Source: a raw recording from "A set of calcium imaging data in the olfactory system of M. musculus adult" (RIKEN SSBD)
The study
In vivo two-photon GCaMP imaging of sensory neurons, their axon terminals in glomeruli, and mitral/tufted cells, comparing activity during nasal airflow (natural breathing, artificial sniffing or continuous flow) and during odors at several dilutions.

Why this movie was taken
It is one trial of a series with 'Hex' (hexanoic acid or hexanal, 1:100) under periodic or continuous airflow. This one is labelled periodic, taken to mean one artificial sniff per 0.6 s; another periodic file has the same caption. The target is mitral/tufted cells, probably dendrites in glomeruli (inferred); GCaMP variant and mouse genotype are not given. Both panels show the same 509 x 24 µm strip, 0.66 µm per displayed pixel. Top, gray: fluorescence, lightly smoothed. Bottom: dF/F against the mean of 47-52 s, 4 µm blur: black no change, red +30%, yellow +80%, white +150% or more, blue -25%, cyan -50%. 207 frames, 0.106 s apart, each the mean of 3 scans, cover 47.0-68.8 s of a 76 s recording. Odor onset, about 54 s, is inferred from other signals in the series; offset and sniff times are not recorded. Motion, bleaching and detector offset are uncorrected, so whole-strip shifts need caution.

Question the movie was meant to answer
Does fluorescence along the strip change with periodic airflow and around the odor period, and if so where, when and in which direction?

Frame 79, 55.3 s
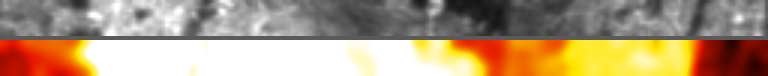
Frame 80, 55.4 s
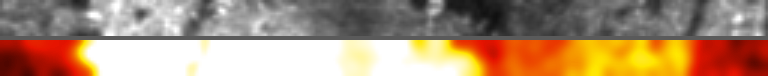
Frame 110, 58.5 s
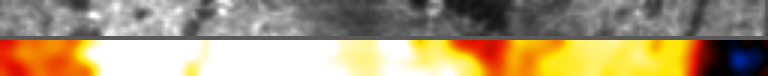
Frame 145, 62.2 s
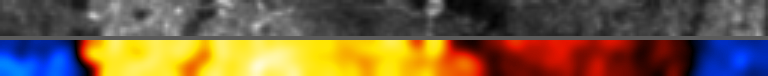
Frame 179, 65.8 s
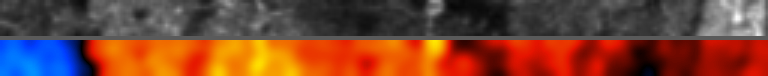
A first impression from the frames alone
The end territory does not fall when the odor plateau collapses; it falls about one sniff later, then keeps sinking. Seen: at nearly matched trough phases, the middle tissue collapses between 60.7 and 61.3 s, while the end territory is almost unchanged (a mixture slightly above and below its mean). It then drops to about -20 to -25% at 61.9 s and towards -50% from 63 s, while the middle tissue is already pulsing again. The bright neuropil also takes its deepest fall after 61.3 s, but its phase is changing, so its delay is less secure. Inference: post-odor suppression of flanking glomeruli may be a slower process started by offset (or by the next clean sniff) rather than simple loss of odor drive; delayed inhibition or a rebound drop in receptor-neuron firing are candidates.

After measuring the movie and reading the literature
One glomerulus switches off late after odor
When an odor stopped, one patch at the edge of a strip of mouse olfactory bulb held its signal about half a second to one second longer than the middle of the strip in all four trials, and then sank well below its resting level for several seconds.

Untested first: the cause. There is no receptor-axon or glutamate signal, airflow or odor record, blank-odor trial or second animal.

Seen in 4 of 4 trials of one field: after odor the left-end territory falls later than the middle. In the main movie its value is unchanged between frames 130 and 136 (+0.08 both times) while the middle loses about 70% of its increase. It then sinks to about -0.7 while neighbours pulse again. The half-fall lag is 0.93 and 1.02 s with periodic airflow and 0.49 and 0.47 s with continuous airflow, against at most 0.07 s at onset. The time of steepest fall gives 0.95, 0.84, 0.63 and 0.63 s.

Could processing have made it? Three-scan averaging blurs time by 0.1 s, less than the lag. Four display transforms keep it (0.41-1.08 s), and subtracting scattered light from the middle does not remove it. In-plane motion is small; axial motion is not measured. The excerpt stops at 68.8 s, so full recovery is not followed.

Some measurements narrow the claim. Under continuous airflow the end begins to fall with the others and crosses baseline with the middle, though 0.76 s after the right-centre tissue. In file 36 it crosses baseline with the right-centre. Cutting the analysis at 61.6 s reduces the main lag to 0.10 s, because most of the end's fall comes later. The right bright neuropil is also late, by 0.17-0.58 s. So the lag concerns the bulk of the fall, not every landmark.

Does drive continue during the delay? Under continuous airflow every end block rises again (21/21 in both trials), while middle and right-centre blocks do not (0/24, 0/27, 0/24). In periodic trials the end rises in 21/21 blocks, but the right-centre also does in 25/27 and 22/27, so pulses there do not discriminate. I favour a prolonged, glomerulus-specific drive followed by undershoot, at 50%. Offset-started inhibition (25%) and brief disinhibition (15%) remain. Inhibition triggered by the middle's rebound is disfavoured, since the end falls without a comparable rebound under continuous airflow. The reader's 'slower process started by offset' is therefore possible but not shown.

The source paper was not found; the label Fig8-S8 suggests that it may plot these trials. The nearest opened paper, PMC8059884, reports glomerulus-specific glutamate signals that return slowly after odorant offset; PMC13066794 reports post-odor suppression of responders. What is left is a measured offset lag with nearly no onset lag, in one patch under two airflow modes: a repeatable new case of a known kind.

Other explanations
(1) Delayed inhibition or rebound drop started by offset sets the delay (25%). For: slow slide, lost air pulses. Against: does not by itself explain the rise under continuous airflow. A version triggered by the middle's rebound is disfavoured: with continuous airflow the middle has no comparable rebound, yet the end falls then too.
(2) Brief disinhibition when the middle collapses (15%). For: rise during the collapse, 2/2 continuous trials. Against: in periodic trials the extra pulses are not larger than earlier ones.
(3) First clean sniff as trigger: not needed under continuous airflow, but odor is pulsed there at 0.6 s, so not excluded.
(4) Indicator decay: insufficient; steepest falls within odor cycles -3.3 to -5.6/s, after offset -1.8 to -3.2/s.
(5) In-plane motion: <=0.25 px change. Axial motion not measured; repetition and sharp border argue against it.
(6) Scattered light from the middle: would advance, not delay, the fall. Subtracting 2-15% of the middle's change leaves t50 at 61.80-61.85, 61.68-61.71, 61.32-61.42, 61.33-61.46 s. At 15% it also removes the early step under continuous airflow (t20 61.14, 61.15 s), so that step may be scatter; the fraction is unknown.
(7) Adaptation already running: -0.12/s in late odor against about -0.5/s after in main.

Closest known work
Nearest opened: PMC8059884 (passages), glutamate input to mouse mitral/tufted glomeruli: prolonged increases returning slowly after odorant offset, response patterns differing between glomeruli for the same odorant, MT suppression nearly always with glutamate suppression. Left as new: the measured offset lag beside a near-zero onset lag, followed by undershoot, in one patch under two airflow modes.
PMC13066794 (opened in passages): mouse MT glomeruli and locust projection neurons; ON responders suppressed after odor, persistent inverted OFF state. Differs: no sub-second offset order between adjacent glomeruli in the passages read.
PMC3610170 (opened in passages): offset responses in awake mice can follow sniff bursts; here pulses stay at 0.60 s in periodic trials.
PMC6597857, PMC3578271 (abstracts only): inhalation-linked dynamics by cell type; juxtaglomerular neurons coding odor offset. Patterson 2013 (cited in PMC8059884, not opened): odor afterimage.

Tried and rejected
Sniff-phase artefact: rejected (cycle averaging, near-zero onset lag). One bright spot: rejected (sub-columns, blocks). Display transform: rejected; raw gray, linearised, pedestal +0.1 and gamma 1.8 give end lags of 0.85-0.95, 0.91-1.08, 0.46-0.50, 0.41-0.47 s. Scattered light as cause of the lag: rejected. In-plane motion, indicator limit: rejected. Sniff-period change: none in periodic trials. My first version said the end alone keeps pulsing; withdrawn for periodic trials because R1 does too. 'No fall at offset' holds only for periodic trials. Zero-crossing does not separate end from middle under continuous airflow.

